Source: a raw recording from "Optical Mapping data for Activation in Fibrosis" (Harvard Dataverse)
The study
Voltage-dye optical mapping of paced atria from 7 animals, 3 controls and 4 with a history of persistent atrial fibrillation, each paced from four sites, to record electrical activation.

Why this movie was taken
It is one recording of that collection, not chosen for what it shows, and may be uneventful. It films the epicardium of the left atrial roof of an isolated, perfused goat heart, control animal G19009, with di-4-ANEPPS (voltage dye) and blebbistatin to suppress contraction. Pacing is from the 'right' electrode (pulmonary-vein side; may not match the screen side): regular S1 beats every 500-600 ms, then one premature S2. Stimulus instants are not given; the authors' analysis windows are 18-218 ms (last S1) and 318-518 ms (S2) from movie start; listed coupling 260 ms, unverified. Left: raw fluorescence. Right: same field, -dF/F against the first 40 ms, -0.4% (black) to 4.0% (white), brighter = depolarised, lightly smoothed. Dim areas are noisy; drift and motion are uncorrected. Field 17 x 17 mm, 85 µm per camera pixel (enlarged 2x); 500 frames, 2 ms each, a 1 s excerpt (2.782-3.782 s) of a 6 s recording.

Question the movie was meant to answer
When and where does the tissue depolarise and recover around the paced beats, and does any activity spread across the field?

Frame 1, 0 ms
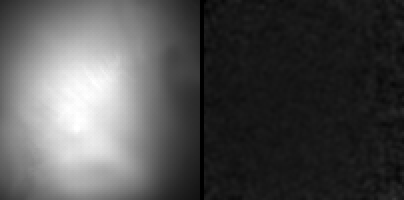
The atrial myocytes of this left atrial roof are electrically quiet, most likely in diastole between paced beats. The -dF/F signal sits near zero everywhere, with no depolarised patch or front. Because the first 40 ms define that zero, a flat map shows only that voltage is close to its early average; the coming upstroke will test whether this is true rest.

Working atrial myocytes rest at roughly -70 to -80 mV, held there by potassium conductance. A stimulus opens sodium channels, and the current passes through gap junctions to excite the next cells, usually faster along muscle bundles than across them. Calcium current then sustains the action potential, potassium currents end it, and sodium channels must recover before the cells can fire again. Di-4-ANEPPS in the membranes reports this voltage, mainly from the superficial wall, while blebbistatin blocks myosin so that contraction distorts the signal less.

The experiment compares the last regular S1 beat with a premature S2, which should meet less recovered tissue and may conduct more slowly. Fine oblique striations in the raw fluorescence may mark superficial bundles. The dimly fluorescing flank gives a noisier trace, so its speckle is not evidence of local activity.

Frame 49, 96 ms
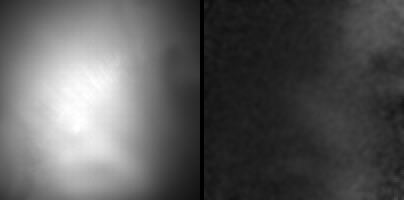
An activation wave has reached the roof, and the atrial myocytes along the dimly fluorescing flank are depolarising, almost certainly in response to the last S1. The tissue stayed near baseline through about 88 ms, which supports the earlier reading of diastole. The upper flank rises first, from about 90 ms, and the lower flank follows 2-3 ms later. By 96 ms, -dF/F reaches about 1% at the upper flank, 0.5% at the lower flank and 0.3% toward the brightly stained centre, while the opposite side remains near rest. The middle of the flank is weaker.

This gradient suggests that excitation enters from the flank and is heading across the field, with sodium current in each cell passing through gap junctions to bring the next to threshold. The two ends of the flank, more than 10 mm apart, start within 2-3 ms of each other. That is too close for one wave running along the flank at normal atrial speed, known elsewhere to be roughly 0.5-1 mm/ms. A broad front arriving almost side-on, or rising from deeper layers, fits better than a point source in view.

The optical upstroke is probably still under way, blurred by light from deeper layers. Weak patches on the flank before 80 ms are more likely drift or motion than early activation.

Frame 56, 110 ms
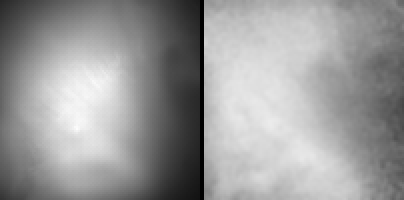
The S1 wave has swept the left atrial roof, and by 110 ms nearly all the brightly stained myocardium is depolarised, with -dF/F around 2.5-3.3%. The front did not advance evenly. By 100 ms, one lobe lay obliquely across the centre while another had brightened near the lower flank. By 104 ms they had joined, with the sharp leading edge lying roughly parallel to the striations. The side opposite the flank fired last, passing mid-upstroke at about 106-107 ms.

The sharp edge moves mainly across the striations, toward the far side, at roughly 0.7-1 mm/ms. The upper end of the central lobe spreads along them faster, at an apparent 1.7-1.9 mm/ms. This contrast fits preferential conduction along bundles if the striations mark them. However, the faster figure exceeds the 0.9 mm/ms or so typical of human atria (PMC8231908), so part of it may come from a front meeting the surface obliquely.

The lower lobe refines my earlier single-front reading: it may be a second entry route or a breakthrough from deeper layers. The more diffuse rise ahead of the sharp edge also hints at deeper activation, but scattered light can lengthen an optical upstroke by several milliseconds (PMC4400155).

The flank fired first yet stays dimmer, probably because of weak dye signal or background light rather than partial depolarisation. No recovery is visible yet.

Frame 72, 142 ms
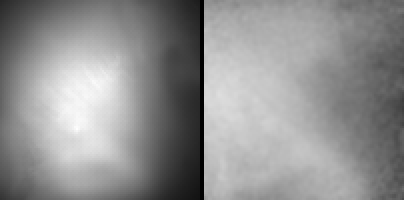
The S1 wave has finished crossing the roof, and the myocytes are now beginning to repolarise, those nearer the flank a little ahead. The side opposite the flank had passed mid-upstroke by about 107 ms and completed its optical upstroke around 114-120 ms, the lower corner last. From then on, -dF/F declines slowly across the field. By 142 ms it has fallen from about 3.5% to 3.2% on the late-activated side, a loss of about 10%, and from 2.9% to 2.4% in the upper centre, a loss of about 17%. No second front appears.

A rise lasting milliseconds followed by a decline over tens of milliseconds fits the atrial action potential. Sodium channels have probably inactivated, while outward potassium currents, including I_to and I_Kur, start to outweigh inward calcium current. The late-activated side stays brightest, as expected if it recovers later, although its optical signal is also larger at peak and uncorrected motion could contribute. The tissue is still well above baseline and probably refractory.

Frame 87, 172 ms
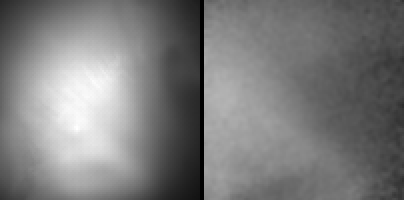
The atrial myocytes are continuing to repolarise across the whole roof, with the flank and adjoining upper tissue further along than the opposite side. By 172 ms, -dF/F has fallen to roughly 2.2-2.5% on the late-activated side, about 1.4% in the upper centre and 0.8-1% along the flank. The upper centre has lost half its peak signal but the late side only about 30%, so a fixed amplitude difference cannot explain the gradient.

The late side reaches the same fraction of recovery some 15-20 ms after the upper centre, yet it fired only about 7 ms later. Activation order therefore explains part of the lag, and the late-side myocytes probably also have longer action potentials. The oblique boundary between these regions, roughly parallel to the striations, shifts gradually toward the late-activated side. This is probably a staggered sequence of recovery rather than a propagated wave: delayed-rectifier potassium currents are likely growing as calcium current wanes, while gap junctions smooth differences between neighbours. Drift or residual motion could add small offsets.

The patch at the lower edge is also ahead of its neighbours, having lost just over half its signal. Much of the roof remains depolarised, and no new activation appears.

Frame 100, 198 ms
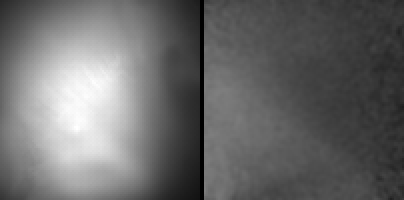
The roof's myocytes are moving into late repolarisation, with the late-activated side still trailing the tissue that fired first. By 198 ms, -dF/F has fallen to about 1.6% in that lagging region, roughly 0.8% in the upper centre and 0.5-0.6% along the flank, where noise makes the remaining signal hard to judge. The decline is smooth, and no front or re-excitation appears.

As a fraction of their peaks, the late side retains about 46% and the upper centre about 26%. The late side passed its halfway point near 194 ms, some 22 ms after the upper centre, although it fired only about 7 ms later. This keeps a longer action potential there likely, beyond simple activation order. The late side is now losing more absolute signal than the upper centre, as expected when early tissue nears rest and later tissue catches up.

The lower-edge patch remains about a quarter dimmer than the tissue just above it, so it has not blended in. Delayed-rectifier current is probably now joined by growing I_K1, which pulls the membrane toward rest. Sodium channels should begin to recover as voltage becomes more negative, probably earliest near the flank, but only the response to S2 can test excitability.

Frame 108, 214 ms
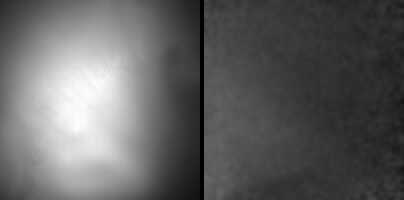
The myocytes across the roof are finishing repolarisation, and the late-activated side is closing the gap on the tissue that fired first. Over these 16 ms, -dF/F there falls from about 1.6% to 1.2%, while the upper centre eases only from about 0.8% to 0.5% and the flank nears 0.3-0.4%, within its noise. Just over 100 ms after its upstroke, the late side has lost about two thirds of its peak signal.

The slower loss in the upper centre probably reflects a terminal tail: as voltage nears the potassium equilibrium potential, I_K1 has less driving force left. Drift could also leave a small offset.

The lower-edge patch stands out as dimmer than the tissue just above it. The two fired within about a millisecond or two, but the patch passed half recovery some 8 ms earlier, near 172 ms against 180 ms. That makes early recovery plausible there, and low signal amplitude alone would not explain it. A small drift offset could still exaggerate the difference. No new depolarisation appears.

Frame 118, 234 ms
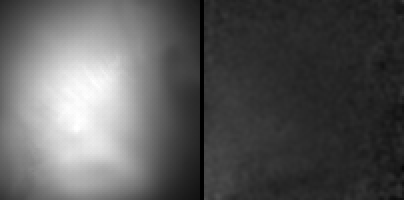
The myocytes are completing the last S1 action potential, and most of the roof is now close to its resting voltage. Between 214 and 234 ms, the late-activated side falls from about 1.2% to 0.6-0.8% -dF/F, the upper centre reaches roughly 0.3%, and the flank is barely separable from noise. Nearly 130 ms after its upstroke, the late side has lost about 80% of its peak signal.

The late side is still falling steadily, at close to the rate of the previous interval, whereas the upper centre has already slowed into its tail. Delayed-rectifier current probably still contributes on the late side, while I_K1 is doing most of the final work elsewhere. The remaining gradient still runs from flank to late side, without a moving edge or re-excitation. The lower-edge patch is losing contrast as its neighbours catch up.

Sodium channels are probably regaining availability across the roof. If the unverified 260 ms coupling holds and latency is similar, S2 should reach the flank near 355 ms.

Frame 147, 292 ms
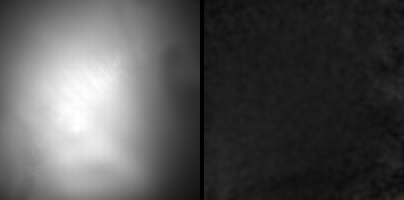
The myocytes have finished repolarising, and the roof is back in electrical diastole. The late-activated side slows into its tail after about 234 ms, falls from 0.6% -dF/F to about 0.3% by 264 ms, and is close to zero by 292 ms. Its action potential took about 150 ms from mid-upstroke to lose 90% of its signal, against roughly 130 ms in the upper centre. The flank-to-late-side gradient has almost disappeared, as expected if it came mainly from staggered recovery. This return to the pre-beat level also supports the first frames as true rest, with I_K1 probably holding the membrane there.

The lower-edge strip sits slightly below its starting level, by less than 0.1%, so drift or residual motion probably adds to its dimness. That offset is too small to explain its whole deficit during repolarisation, so some early recovery there remains likely.

Faint patches rise on the flank by 292 ms, but they are no clearer than those before S1 and do not spread, so they are not evidence of S2. Most sodium channels have probably recovered, although some slower recovery could still affect S2 conduction.

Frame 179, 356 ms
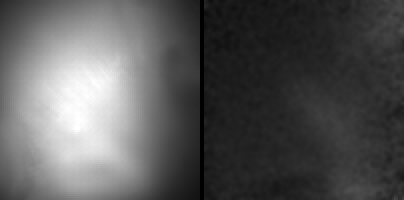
After about 50 ms more of electrical diastole, the roof's myocytes are beginning to depolarise again, almost certainly in response to the premature S2. The tissue stays near baseline through about 350 ms, then by 356 ms -dF/F rises to about 0.5-0.7% at the upper and lower flank and about 0.3% along a broad oblique band into the centre. This rise is coherent and extends into well-stained tissue, unlike the earlier flank speckle. In the centre and lower flank it comes 260 ms after the same S1 stage, supporting the listed coupling if stimulus-to-tissue latency is similar.

Sodium channels have evidently recovered enough to support a response here. The upper flank is the exception: it led clearly in S1, at about 1%, but reaches only about 0.65% at the matching moment of S2 and so runs roughly 2 ms late. Slightly slower conduction into that corner, or a small shift in the entry route, could cause this. The central band looks detached from the upper flank mainly because that lead is reduced; its diffuse edges still allow a deeper contribution or scattered light. The opposite side remains near rest, so conduction across the roof cannot yet be judged.

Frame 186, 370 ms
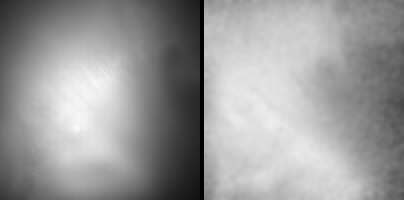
The premature S2 has excited the whole well-stained roof, so its myocytes had recovered enough to fire and conduct. By 360 ms a central lobe lies obliquely across the field and a second has brightened near the lower flank. They merge by 364 ms, and by 370 ms -dF/F is about 2.5-3.3% outside the dimmer flank. This two-lobe sequence closely resembles S1, so the same pathways probably carried both beats over most of the roof.

The sharp edge again crosses the striations at roughly 0.7-1 mm/ms, with faster apparent spread along them. Activation comes 260 ms after S1 across nearly all the well-stained tissue, to within about half a millisecond. The upper flank alone runs 1.5-2 ms late. Marked slowing or block is therefore absent at this coupling, probably because sodium channels had largely recovered during diastole, with only a slight delay where the wave enters the upper corner.

The far side rises diffusely before the sharp oblique edge arrives, as in S1, supporting a deeper contribution, though scattered light remains possible. The flank's lower signal again suggests weak staining or background light.

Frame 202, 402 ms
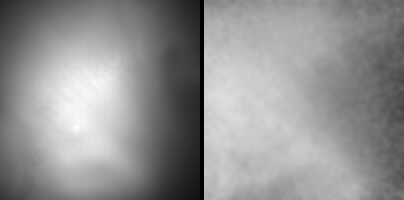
The S2 wave has completed its crossing, and the myocytes are starting to repolarise much as they did after S1. The far edge opposite the flank completed its optical upstroke near 374-378 ms at about 3.6% -dF/F, having passed mid-upstroke by 367 ms. That timing falls 260 ms after its S1 counterpart, again arguing against marked slowing.

By 402 ms, -dF/F has eased to about 3.2% on the late side, 2.5% in the upper centre and 1.2-1.8% along the flank, within about 0.2% of the matching S1 stage. I_to and I_Kur probably again outweigh calcium current. Atrial action potentials often shorten after a premature beat, but no shortening shows yet; later repolarisation will test this better.

The lower-edge patch, bright around 370 ms, dims ahead of its neighbours again. This repeat argues against slow drift alone, leaving early recovery or beat-locked motion. No second front appears.

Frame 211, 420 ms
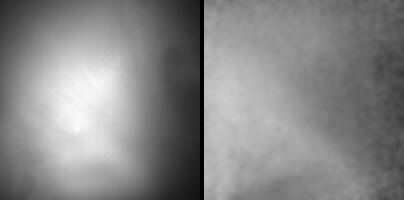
The roof's myocytes are continuing the S2 repolarisation, again with the tissue near the flank leading and the late-activated side trailing. Between 402 and 420 ms, -dF/F falls from about 3.2% to 2.9% on the late side, from 2.5% to 1.9% in the upper centre and to 1-1.4% along the flank. These values equal or slightly exceed those 260 ms earlier in S1, so the early part of the action potential is not shortened.

The oblique boundary retreats roughly 3-5 mm toward the late side, at about 0.15-0.25 mm/ms, several times slower than the activation front. This is probably graded recovery, with delayed-rectifier current growing as calcium current wanes. The late side lags the upper centre by about 25-30 ms at equal signal. Its larger optical signal inflates that figure, but it also lags when each region is scaled to its own peak, and by more than the 7 ms activation delay. The S2 beat therefore repeats the S1 evidence for longer action potentials on the late side.

The lower-edge patch also dims further, again ahead of its neighbours, and no new depolarisation appears.

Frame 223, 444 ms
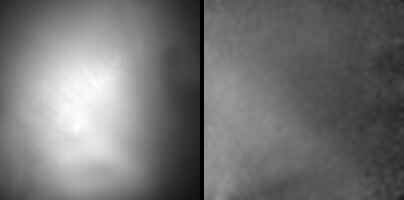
The roof's myocytes are moving through the main repolarisation phase of the S2 beat, and every region is losing signal together. Between 420 and 444 ms, -dF/F falls from about 2.9% to 2.1% on the late-activated side, from 1.9% to roughly 1.1% in the upper centre, and to around 0.6-0.75% along the flank. The late side now falls about twice as fast as before 420 ms, probably because delayed-rectifier current outweighs a shrinking calcium current.

These levels match those 260 ms earlier in S1, so the premature beat still shows no clear shortening. Sufficient diastolic recovery could explain that.

The lower-edge patch is down to about 1%, while the late-side corner a few millimetres away still holds about 2%, with a steep border between them. Both regions peaked near 3%, and the corner fired only about 6 ms later, so most of the difference must arise during recovery. The tissue shifts by only a few micrometres here, too little to produce a 1% step, although it may sharpen the border. A regional difference in action potential duration therefore fits better than motion of a fold. No re-excitation appears.

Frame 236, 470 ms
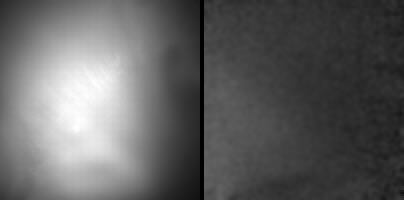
The myocytes are entering late repolarisation of the S2 beat, with the tissue near the flank approaching rest first and the late-activated side still trailing. Between 444 and 470 ms, -dF/F falls from about 2.1% to 1.2% on the late side, from 1.1% to 0.5% in the upper centre, and to roughly 0.3-0.4% along the noisy flank. The late side keeps falling steadily while the upper centre slows, as in S1, so I_K1 is probably finishing repolarisation in the upper centre while delayed-rectifier current still dominates on the late side.

The late side reached this level about 255 ms earlier in S1, and the upper centre shows a similar advance, although both had tracked S1 at 260 ms or slightly more near half recovery. The premature action potential is therefore starting to finish about 5 ms early. This small shortening appears in widely separated regions, which favours a real change in late repolarisation, perhaps more residual potassium conductance or less calcium current after a short diastole. Drift or motion of a few tenths of a percent could still contribute.

The late-side corner still holds about 1.1% while the neighbouring lower-edge patch is near 0.5%, so the recovery difference between them persists. No re-excitation appears.

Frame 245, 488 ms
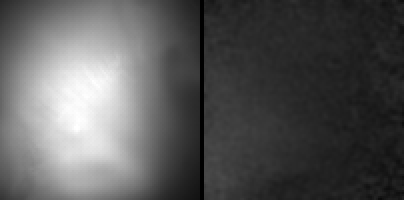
The roof's myocytes are completing the S2 action potential, and the late-activated side has now begun its own terminal tail. Between 470 and 488 ms, -dF/F there falls from about 1.2% to 0.7%, a slower rate than in the preceding interval, while the upper centre eases to about 0.3% and the flank approaches its noise. I_K1 is therefore probably taking over from delayed-rectifier current on the late side, as it seemed to do earlier in the upper centre.

These levels are slightly below those 260 ms earlier in S1, so the tail runs about 5-7 ms early across most of the roof. This supports a small shortening confined to late repolarisation, though slow drift matters more as the signal shrinks.

The remaining signal is strongest in the lower part of the late side, near the corner that activated last, which fits delayed recovery there. The lower-edge patch remains dimmer than its neighbours. The decline is smooth, with no front or re-excitation, while sodium channels are probably regaining availability across the roof.

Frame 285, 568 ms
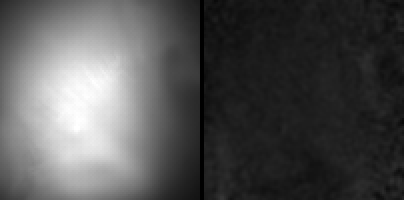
The roof's myocytes have finished the S2 action potential and returned to electrical diastole. The late-activated side falls from about 0.7% -dF/F to 0.4% by 502 ms and is below 0.2% by 528-542 ms, erasing most of the gradient from the flank. It lost 90% of its signal about 140 ms after mid-upstroke, against nearly 150 ms in S1, so the premature beat shortened by roughly 5-10 ms, almost all of it in late repolarisation. I_K1 is probably now holding the cells at rest, with sodium channels largely available again.

Faint patches appear on the flank and near the lower late-side corner by 554-568 ms. On the flank a pale streak borders a darker spot, unlike the patches seen at 292 ms after S1, so there is no good evidence that this motion is locked to the atrial beat. The whole image shifts by about 4-5 micrometres at this time, which makes tissue movement the likely cause. The patches neither strengthen nor spread like a front, so there is no evidence of an extra beat or re-entry.

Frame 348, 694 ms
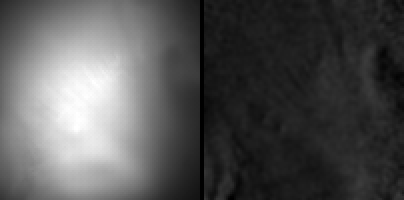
The roof's myocytes stay in electrical diastole through at least 672 ms, and the faint change by 694 ms looks more like tissue movement than a new action potential. Once the weak patches of 568 ms fade, -dF/F stays near zero from about 588 to 652 ms, with I_K1 probably still holding the cells at rest.

Around 672 ms a paler streak reappears on the upper flank. By 694 ms it borders a darker patch, fine stripes follow the striations, and bright-dark pairs appear in the opposite lower corner. These alternating signals sit on anatomical edges and emerge at both ends of the field together, as expected when the tissue shifts beneath fixed camera pixels. No upstroke in view precedes them, so the pull probably comes from elsewhere, perhaps ventricular contraction or perfusion, if either was active.

A broad rise of only about 0.2-0.3% also spans the flank side. It is far weaker than either paced upstroke, but an early depolarisation cannot yet be excluded; a true wave should strengthen and spread within milliseconds.

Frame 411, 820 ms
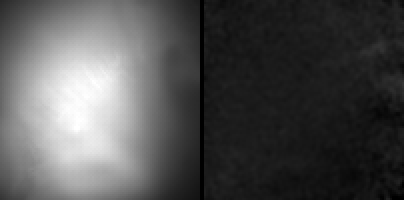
The roof's myocytes remain in electrical diastole, and the faint rise at 694 ms did not become an action potential. Instead of strengthening and spreading, it fades by 716-736 ms and leaves the field almost flat at 756 ms. By 778 ms the pattern has partly reversed: the flank side dips slightly below its starting level, while the dark upper-flank patch turns pale. Membranes held near the potassium equilibrium potential by I_K1 have little room to hyperpolarise, so this swing fits tissue shifting one way by about 10 micrometres and then rebounding by about 5 the other way, far better than a voltage change. It largely settles by 800-820 ms.

Small pale patches persist on the flank at 820 ms without spreading. Their arrangement differs from the streak and dark spot at 568 and 694 ms and closely resembles the flank patches seen just before S1. They are therefore probably a recurring drift or slow movement in weakly fluorescing tissue, with no link to a particular atrial beat.

The roof has now stayed quiet for about 280 ms after S2 recovery, with no sign of re-entry or a spontaneous beat.

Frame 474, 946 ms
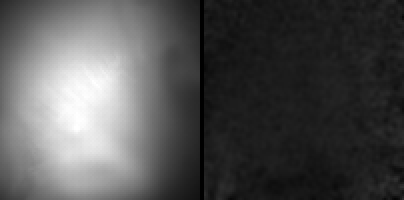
The roof's myocytes remain in electrical diastole, with no depolarisation since S2 recovery finished about 400 ms ago. The pale flank patches and neighbouring dip seen at 820 ms give way near 848-856 ms to a weak return of the 694 ms arrangement, a pale streak beside a dark spot on the upper flank, which partly reverses by about 884 ms. The well-stained tissue stays near zero throughout, with I_K1 probably still holding the cells near the potassium equilibrium potential, and the return to the starting level by 912-924 ms shows little net drift.

By 946 ms, the lower-edge patch dips slightly below baseline, while a faint pale spot appears in the lower late-side corner. The overall pattern again resembles the one at 694 ms, at about a third of its strength, and does not spread. Its recurrence without a recent atrial beat points to movement imposed from elsewhere.

About 590 ms have passed since S2 reached the tissue, close to the longest S1 interval, yet no further paced, spontaneous or re-entrant wave has appeared. The premature beat therefore produced a single response within this view.

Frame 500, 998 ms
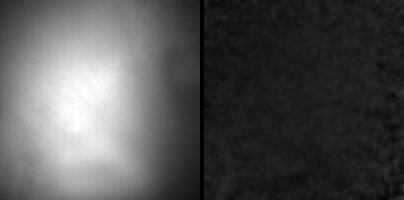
The roof's myocytes remain at rest to the end of the excerpt, about 640 ms after S2 reached them, while the tissue probably shifts and settles once more. From 954 to 972 ms, a pale streak beside a dark patch returns on the upper flank, with bright-dark pairs in the lower late-side corner. The pattern is clearest near 964 ms, with an image shift of about 8 micrometres, never spreads as a front, and has largely faded by 990-998 ms. I_K1 is probably still holding the membrane near rest.

This closely repeats the 694 ms pattern about 270 ms later, without an intervening atrial beat. Each of these shifts followed a weaker one by roughly 115-125 ms, near 568 and 848 ms. A rhythmic outside pull such as ventricular contraction or pump pulsation is therefore plausible, though one repeat of the pair cannot establish it.

Within this view, then, each paced wave crossed the roof once and recovered fully, with no visible re-entry.

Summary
Atrial myocytes rest near the potassium equilibrium potential, fire by sodium current, excite neighbours through gap junctions, and repolarise as potassium currents overtake calcium current. The dye reports this voltage; the currents themselves are inferred. The roof was quiet until about 88 ms. The last S1 wave then entered along the dimly fluorescing flank, upper end first, advanced as two merging lobes at 98-104 ms, passed mid-upstroke everywhere by 108 ms, and peaked on the opposite side near 114-120 ms. Its sharp edge crossed the striations at roughly 0.7-1 mm/ms, with faster apparent spread along them. Recovery was graded, with the flank side leading, and the signal was near zero by 264-292 ms. S2 appeared after 350 ms, repeated the two-lobe pattern 260 ms after S1, and peaked on the late side near 374-378 ms. Recovery ended by about 528-542 ms. The roof then stayed in diastole to 998 ms; weak patterns near 568, 694, 778, 848 and 964 ms probably reflected tissue shifting by 4-10 micrometres.

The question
The movie answers this clearly for the well-stained roof and partly for the flank, where noise hides exact timing. The tissue depolarises at about 90-108 ms (S1) and 352-368 ms (S2), and each wave crosses from the flank to the opposite side. On the late side, 90% recovery takes nearly 150 ms in S1 and about 140 ms in S2. The frame at 370 ms shows S2 nearly complete; 198 and 488 ms show the late side still trailing; 0 and 998 ms show rest. Only two waves spread, with no visible re-entry or extra beat. In another control of this collection (G19008), waves kept returning every 120-160 ms after S2, so such activity would have been seen. Unmarked stimuli prevent latency measurement, and two-dimensional imaging cannot settle the deeper route.

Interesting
1. S2 activation follows S1 by 260 ms to within about half a millisecond across nearly all the well-stained roof, so the myocytes had recovered enough to conduct normally. Only the upper flank runs 1.5-2 ms late. The first half of repolarisation keeps the same timing, but the tail finishes about 5-10 ms early. I am confident of the conduction and moderately confident of the shortening, since drift could add to it. Progressively shorter S2 intervals with motion-corrected duration maps would test both.

2. The late side reaches half recovery about 21 ms after the upper centre but fires only 7 ms later, so its action potentials are about 14-15 ms longer. Recovery is spread over roughly three times the span of activation, and the duration pattern repeats closely in both beats. Scaling each region to its peak does not remove it. Different potassium currents could be responsible, as in mouse left atrium, where lower I_to and I_KACh accompany longer action potentials in the posterior wall (PMC4858288). I am confident of the gradient but not its cause. Microelectrodes and pacing from the opposite side would help.

3. Both beats show a second lobe near the lower flank, nearly simultaneous onset along the flank and a diffuse rise ahead of the sharp edge. Excitation may climb from deeper bundles. My confidence is low to moderate, because scattered light can lengthen the optical upstroke by several milliseconds (PMC4400155) and a broad front from outside the field would also fit. Simultaneous endocardial mapping or transmural electrodes, followed by histology of fibre direction, would test it.

